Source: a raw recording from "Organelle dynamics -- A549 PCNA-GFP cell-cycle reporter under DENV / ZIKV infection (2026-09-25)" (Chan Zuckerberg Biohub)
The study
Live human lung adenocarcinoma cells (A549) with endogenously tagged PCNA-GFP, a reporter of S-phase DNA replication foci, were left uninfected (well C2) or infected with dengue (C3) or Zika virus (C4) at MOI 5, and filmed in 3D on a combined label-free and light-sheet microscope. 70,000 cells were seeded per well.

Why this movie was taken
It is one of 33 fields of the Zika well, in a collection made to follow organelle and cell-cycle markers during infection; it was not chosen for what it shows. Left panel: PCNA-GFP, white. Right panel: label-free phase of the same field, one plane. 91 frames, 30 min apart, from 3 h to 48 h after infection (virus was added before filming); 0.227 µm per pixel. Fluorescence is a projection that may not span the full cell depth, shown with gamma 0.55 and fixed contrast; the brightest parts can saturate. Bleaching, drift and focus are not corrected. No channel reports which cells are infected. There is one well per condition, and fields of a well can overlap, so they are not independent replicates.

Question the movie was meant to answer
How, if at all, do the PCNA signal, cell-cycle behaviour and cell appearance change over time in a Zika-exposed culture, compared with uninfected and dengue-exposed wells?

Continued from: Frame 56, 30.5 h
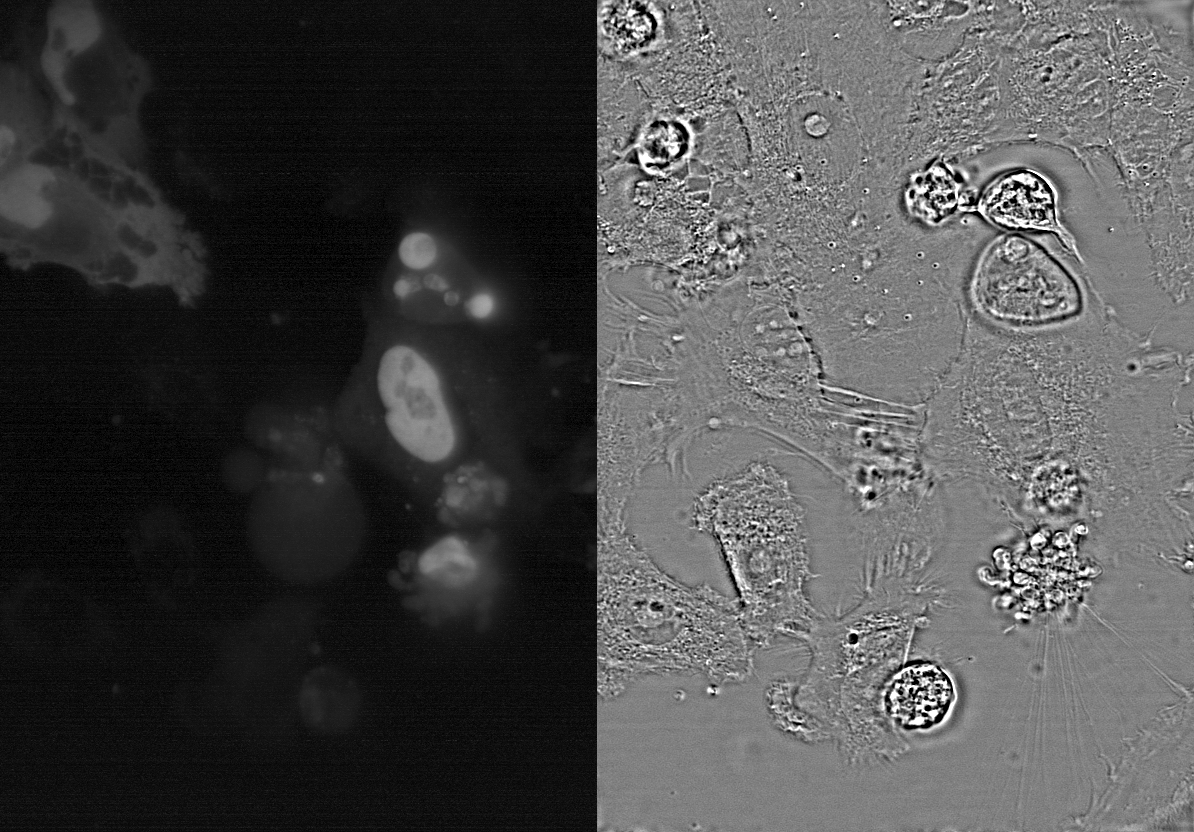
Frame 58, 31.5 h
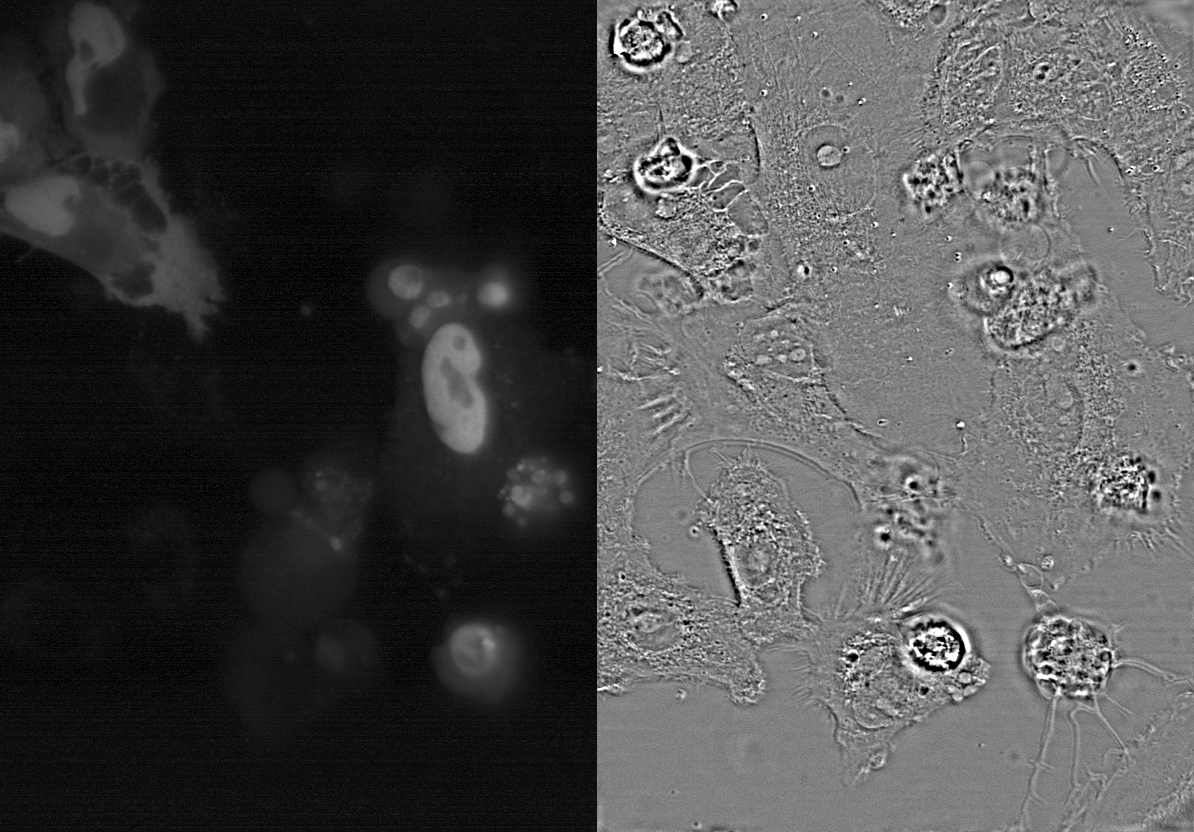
The earlier deaths are passing into secondary necrosis, probably as ATP-starved cells lose ion control, take in water and burst. Of the two PCNA-poor balls at the upper right, one inflates a clear balloon at 31 h, and both are low-contrast ghosts by 31.5 h. The neighbouring remnant keeps its taut edge until 31 h, then loses it. Its largest globule dims within a faint PCNA halo, so nuclear fragments are probably leaking.

The lower-right cell withdraws its blebs by 31 h and rounds up on thick, branching retraction fibres. Its nucleus becomes compact and rim-bright but stays bounded an hour after collapse, unlike the upper-left cell's, so nuclear breakup is slower here. Apoptosis remains likely.

The central nucleus becomes kidney-shaped, with smooth PCNA and nucleolar gaps: deformation continues without replication foci.

In the left-hand cell, PCNA gaps enlarge and phase shows clear spaces between thin strands, much as in the two PCNA-poor cells before they collapsed. This makes real vacuoles or perforations likelier, without separating the two. Its nucleus stays notched around a rounded cytoplasmic zone.

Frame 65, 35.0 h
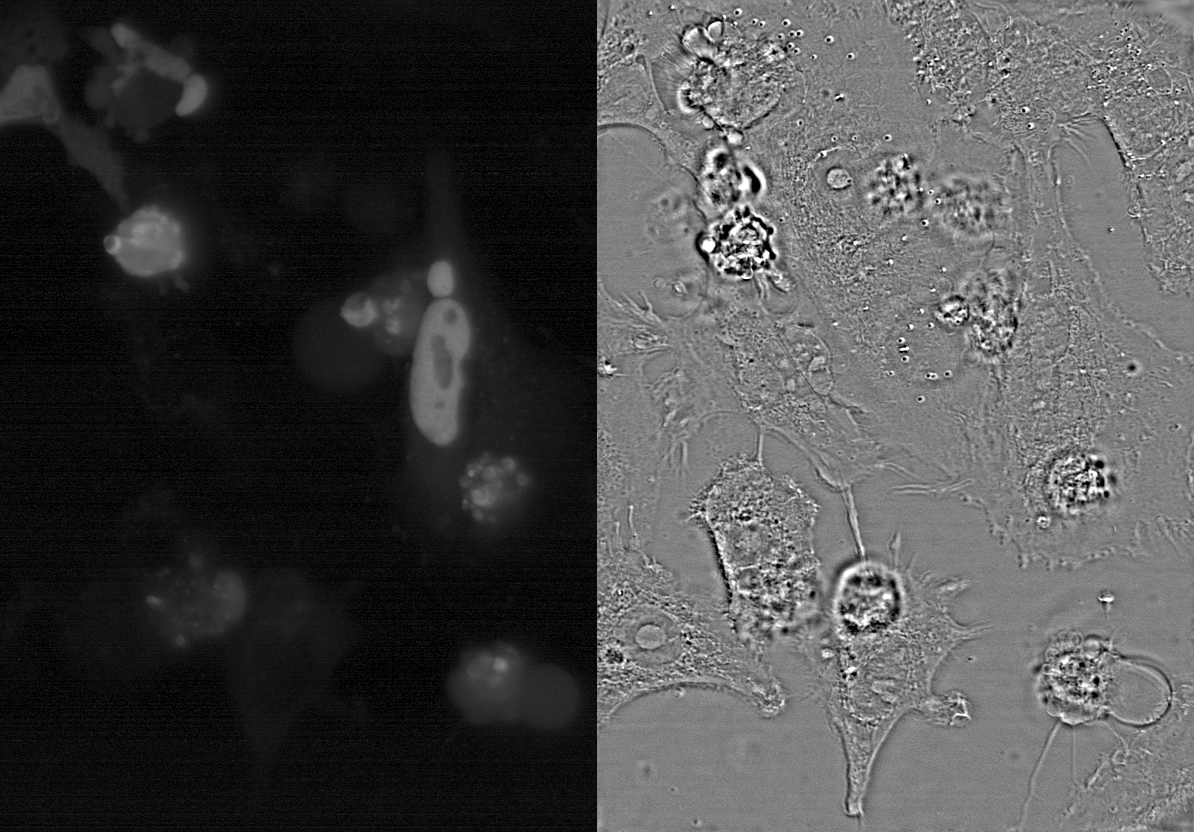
The left-hand cell with cytoplasmic gaps dies, very probably by apoptosis. Most of its gaps close as it narrows by 33 h, so many were probably perforations rather than lasting vacuoles. By 33.5 h it has collapsed into a blebbed ball, in which PCNA soon concentrates. The cell above it probably follows: its nucleus has curved around a round, PCNA-poor zone ever since the cell came into view near 28 h, and by 35 h has separate bright caps at that zone's edge as blebs inflate. Both deaths come hours after nuclear bending around cytoplasm, compatible with a Zika factory but unproven.

The lower-right cell swells out a balloon from 34.5 h. PCNA fills it while the bounded nucleus is lost, so the envelope has failed and secondary necrosis is under way, strengthening the death reading.

The central nucleus elongates as its notch relaxes, then squeezes out small buds at its upper tip by 34.5 h; by 35 h one large, narrow-necked lobe remains. Its smooth PCNA argues for herniation or pulling into the cell's upward process, not fragmentation.

The dead upper-left cell's remnants move onto the still-attached smaller granular cell, perhaps dragged or engulfed.

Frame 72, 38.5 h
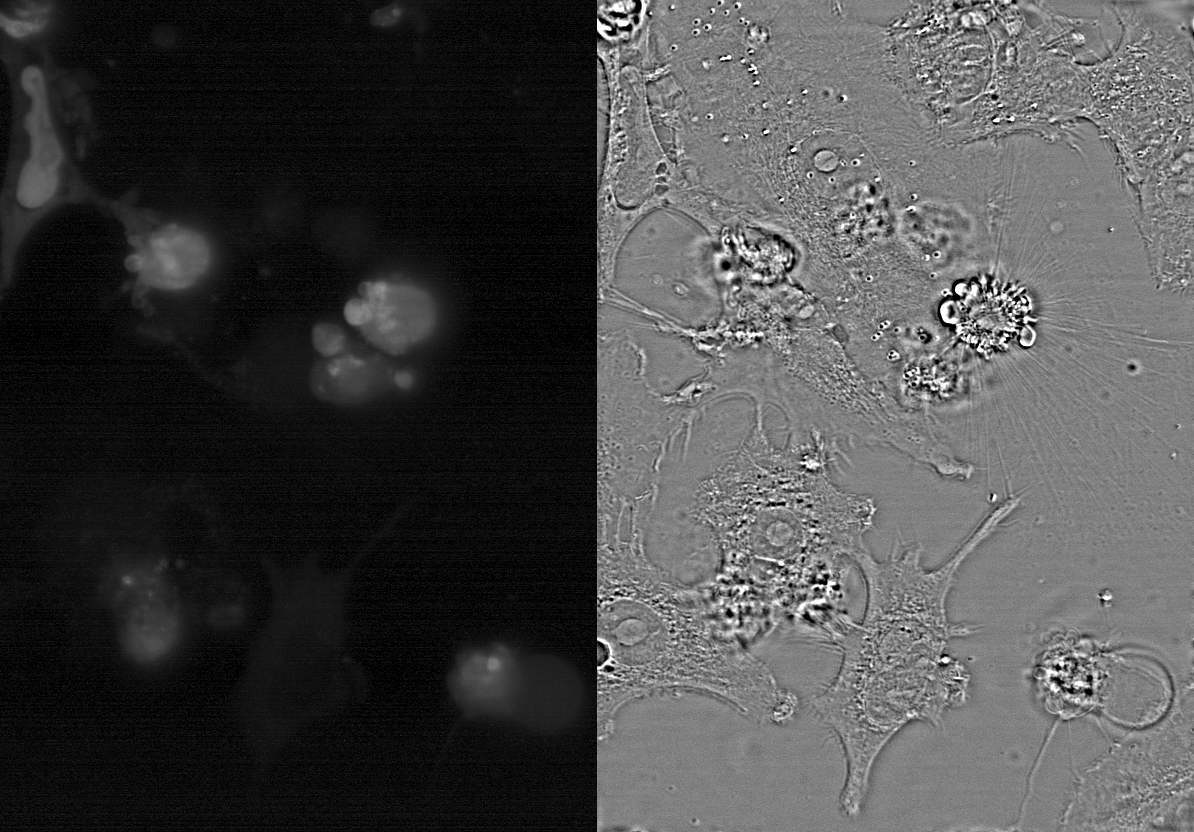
The central cell loses its nuclear compartment, then dies, very probably by apoptosis. Its tip lobe enlarges and tapers until 37 h. By 37.5 h the lobe has vanished, the main nucleus has dimmed by about a third and PCNA in the surrounding cytoplasm has nearly doubled, as expected if the stretched envelope burst at the lobe. The nucleus stays bounded through 38 h, but by 38.5 h the cell has snapped into a blebbed ball on long, radiating retraction fibres. Rupture could have triggered death, or early caspase activity could have made the envelope leak. This is the cell that crawled in from the right by 8 h; in 30 h it neither showed replication foci nor divided, so it was held in a non-replicating phase, G1-like or G2, before dying. Zika's role remains unproven.

Two dead remnants lying on or beside it leave their places as it contracts, so they were probably attached and dragged.

The upper-left cell with bright nuclear caps rounds up by 35.5 h, confirming collapse. The sphere by the open space, one of the two cells of the large granular body, loses its smooth outline by 36 h and ends as granular debris against the smaller granular cell, supporting death. That smaller cell remains spread, with a clear nucleus, as does the sphere's former partner.

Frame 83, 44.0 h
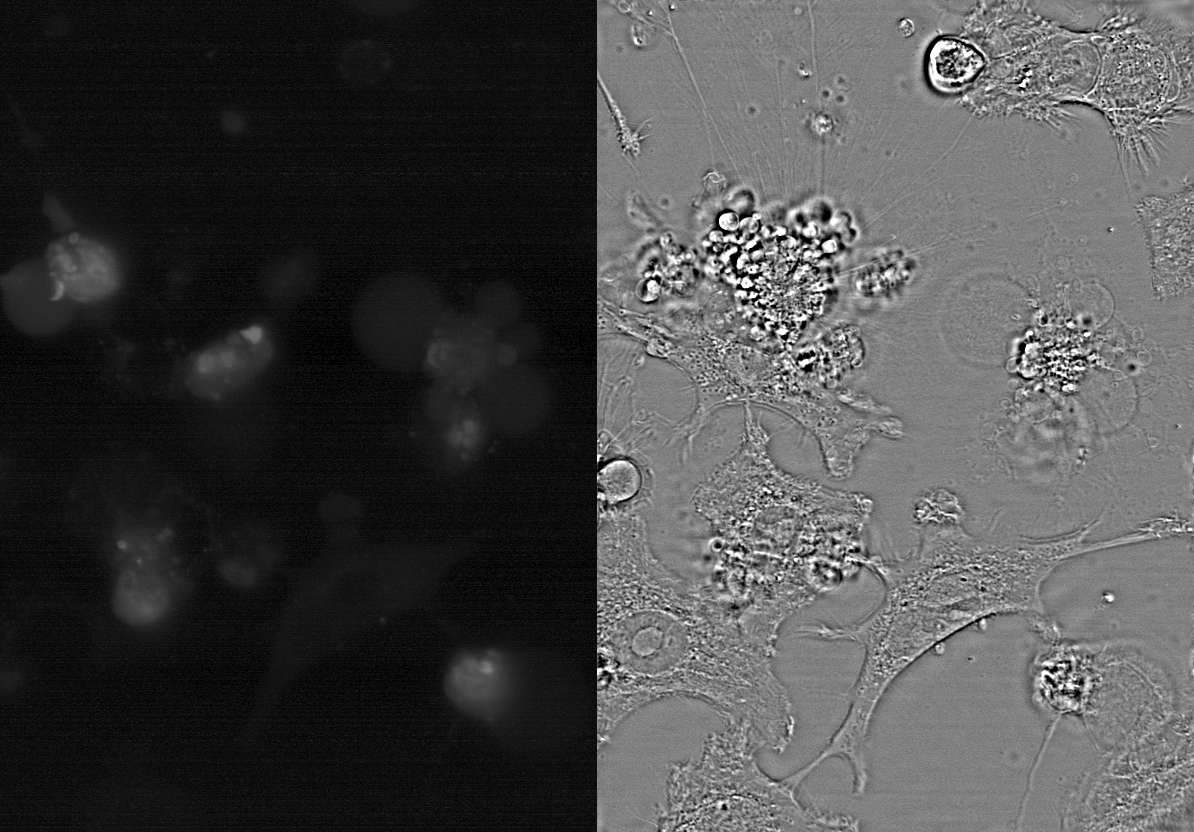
The large, flat, PCNA-poor cell that filled the upper centre collapses. It stays spread with a visible nucleolus through 43 h, then by 44 h has drawn into a heavily blebbed mass on long retraction fibres, pulling along dead remnants that lay on it. This resembles the contraction seen at the earlier apoptotic deaths, but its nucleus cannot be judged and strong cortical contraction can be reversible, so its fate is open. The collapse adds almost no PCNA signal, so PCNA alone undercounts such events among weak expressors.

The central cell becomes secondarily necrotic quickly: within an hour of collapse its nuclear boundary is gone and smooth PCNA-filled balloons surround it, then dim and lose phase contrast. The left-hand corpse swells more slowly, its single balloon growing from 41 h. The lower-right corpse's balloon fades last, suggesting leakage.

At the upper right, a cell blebs at 42.5 h, is a knobbly ball by 43 h and a smooth sphere by 44 h; death seems likelier than mitosis. It may be one of the daughters of the 22.5–23 h division.

The smaller granular cell and its neighbours remain spread, and the lowermost, the survivor of the large granular pair, extends a long process, so loss is uneven. No surviving nucleus shows replication foci, but few express enough PCNA to judge.

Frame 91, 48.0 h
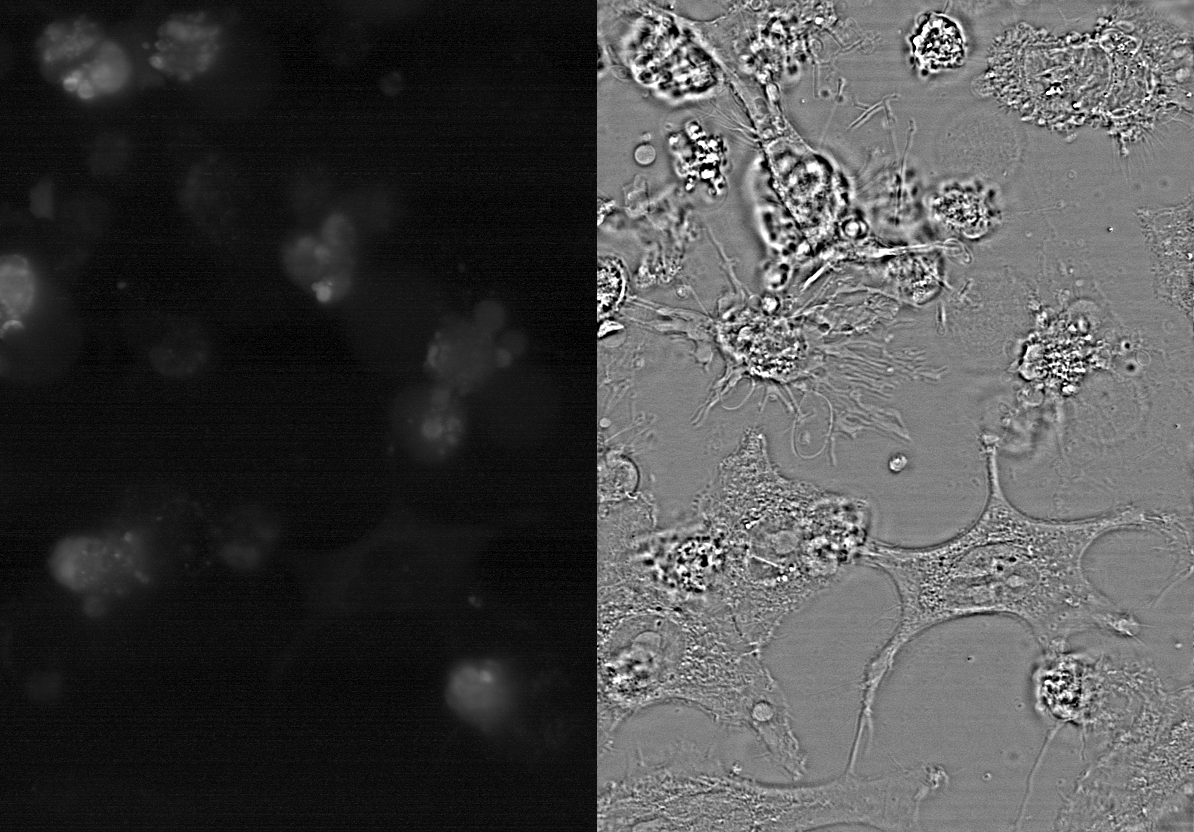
The blebbed cell at the upper centre re-forms a continuous margin and thick processes. It stretches out beaded extensions at 44.5 h, has a bounded body by 45.5 h and reaches widely toward the upper left by 47.5 h. Renewed cortical and adhesive control would explain this and would make the collapse reversible; beaded extensions can also form on dying cells, so survival is uncertain.

The flat cell below it retracts after 46 h, drawing faint PCNA into a compact granular body on radiating fibres by 47 h. Severe stress or early death fits better than smooth mitotic rounding. The upper-right sphere becomes coarse and knobbly by 48 h, strengthening death, while its spread neighbour loses its broad margin. PCNA-bright, fragmented bodies drift in at the upper left from 46.5 h, so cells just outside this field have died too.

The central corpse's largest balloon dims sharply by 48 h, consistent with leakage. The smaller granular cell and the lowermost cell remain spread. No clear replication foci appear in survivors, but weak expression and deaths limit any cell-cycle conclusion; attributing the losses to Zika requires the other wells.

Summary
PCNA gathers at active replication forks and disperses when they are dismantled, so it reports S phase; its confinement also shows whether the nuclear envelope holds. Early on, the cell cycle ran normally in at least one cell: foci sharpened by 4–6 h, coarsened by 8.5 h and dispersed by 9–10.5 h, mitosis came at 12 h and two G1-like daughters at 13 h. A neighbour lost its foci abruptly at 13.5 h and never divided before dying at 22 h. PCNA-poor cells divided at 3–3.5 h and, very probably, at 22.5–23 h.

From 14.5 h several smooth nuclei bent or became lobed, often around granular cytoplasm. Deaths, very probably apoptotic, then accumulated: one daughter by 19.5 h and her sister at 30.5 h, others at 22, 25, 28, 33.5, 35 and 38.5 h. Contraction and blebbing often preceded nuclear breakup; corpses later swelled and lost PCNA, as in secondary necrosis. The large granular body proved to be two cells, one of which died; its partner and the smaller granular cell remained spread at 48 h, and one blebbed cell re-extended.

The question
Partly. This Zika-exposed field changed from replicating and dividing cells (3–13 h) to deformed nuclei (14.5–38 h) and widespread death (19.5–48 h). No cell was seen to enter S phase after about 13 h: the two daughters died 7 and 18 h after birth without visible foci, and the right-hand cell stayed smooth for about 30 h until its envelope leaked. In one uninfected field, by contrast, daughters born near 12 h had foci by 19.5 h; in two uninfected fields replication continued to 45 h or later, and cultures became crowded with few corpses. A third uninfected field had a death near 42 h, and one dengue field had deaths near 24 h and again by 45 h. Loss of cycling and heavy death are therefore greater here than in the uninfected fields viewed, which is compatible with Zika. It is not proof: there is one well per condition, few cells express enough PCNA, infection status is unknown and bleaching was uncorrected. In another study wild-type A549 cells given a low Zika dose kept their confluency for six days (PMC7349056), so such rapid death is not a given.

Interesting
1. Nuclei curved or lobed around cytoplasm hours before several deaths (14.5–19 h, 15.5–27.5 h, 28–35 h, 30–38 h). Viral factories, a centrosome–Golgi cluster or traction could be responsible. The sequence is clear, the cause uncertain: one sister's nucleus lobed at 17 h and relaxed by 19.5 h, eleven hours before she died, and uninfected fields also contain lobed nuclei that replicate. Live ER or viral-replication reporters, microtubule perturbation and blind scoring across wells would test this.

2. The right-hand cell, central by then, lost its nuclear tip lobe and flooded its cytoplasm with PCNA at 37.5 h, an hour before collapse. Envelope rupture is likely; whether it triggered death or followed early caspase activity is open. Filming an NLS reporter, lamin and a caspase sensor every few minutes, with and without caspase inhibitor, would order these events.

3. The upper-left cell carried foci or fine mottling for at least ten hours, lost most foci within 30 min without a clear late-S pattern, then spent over eight hours undivided before death. In HeLa cells mild hydroxyurea also removes the mid and late patterns and prolongs S phase (PMC3447815), so slowed replication, stalling or delayed G2 all fit; I am unsure which. EdU pulses, DNA content and γH2AX, alongside viral staining, could separate them.

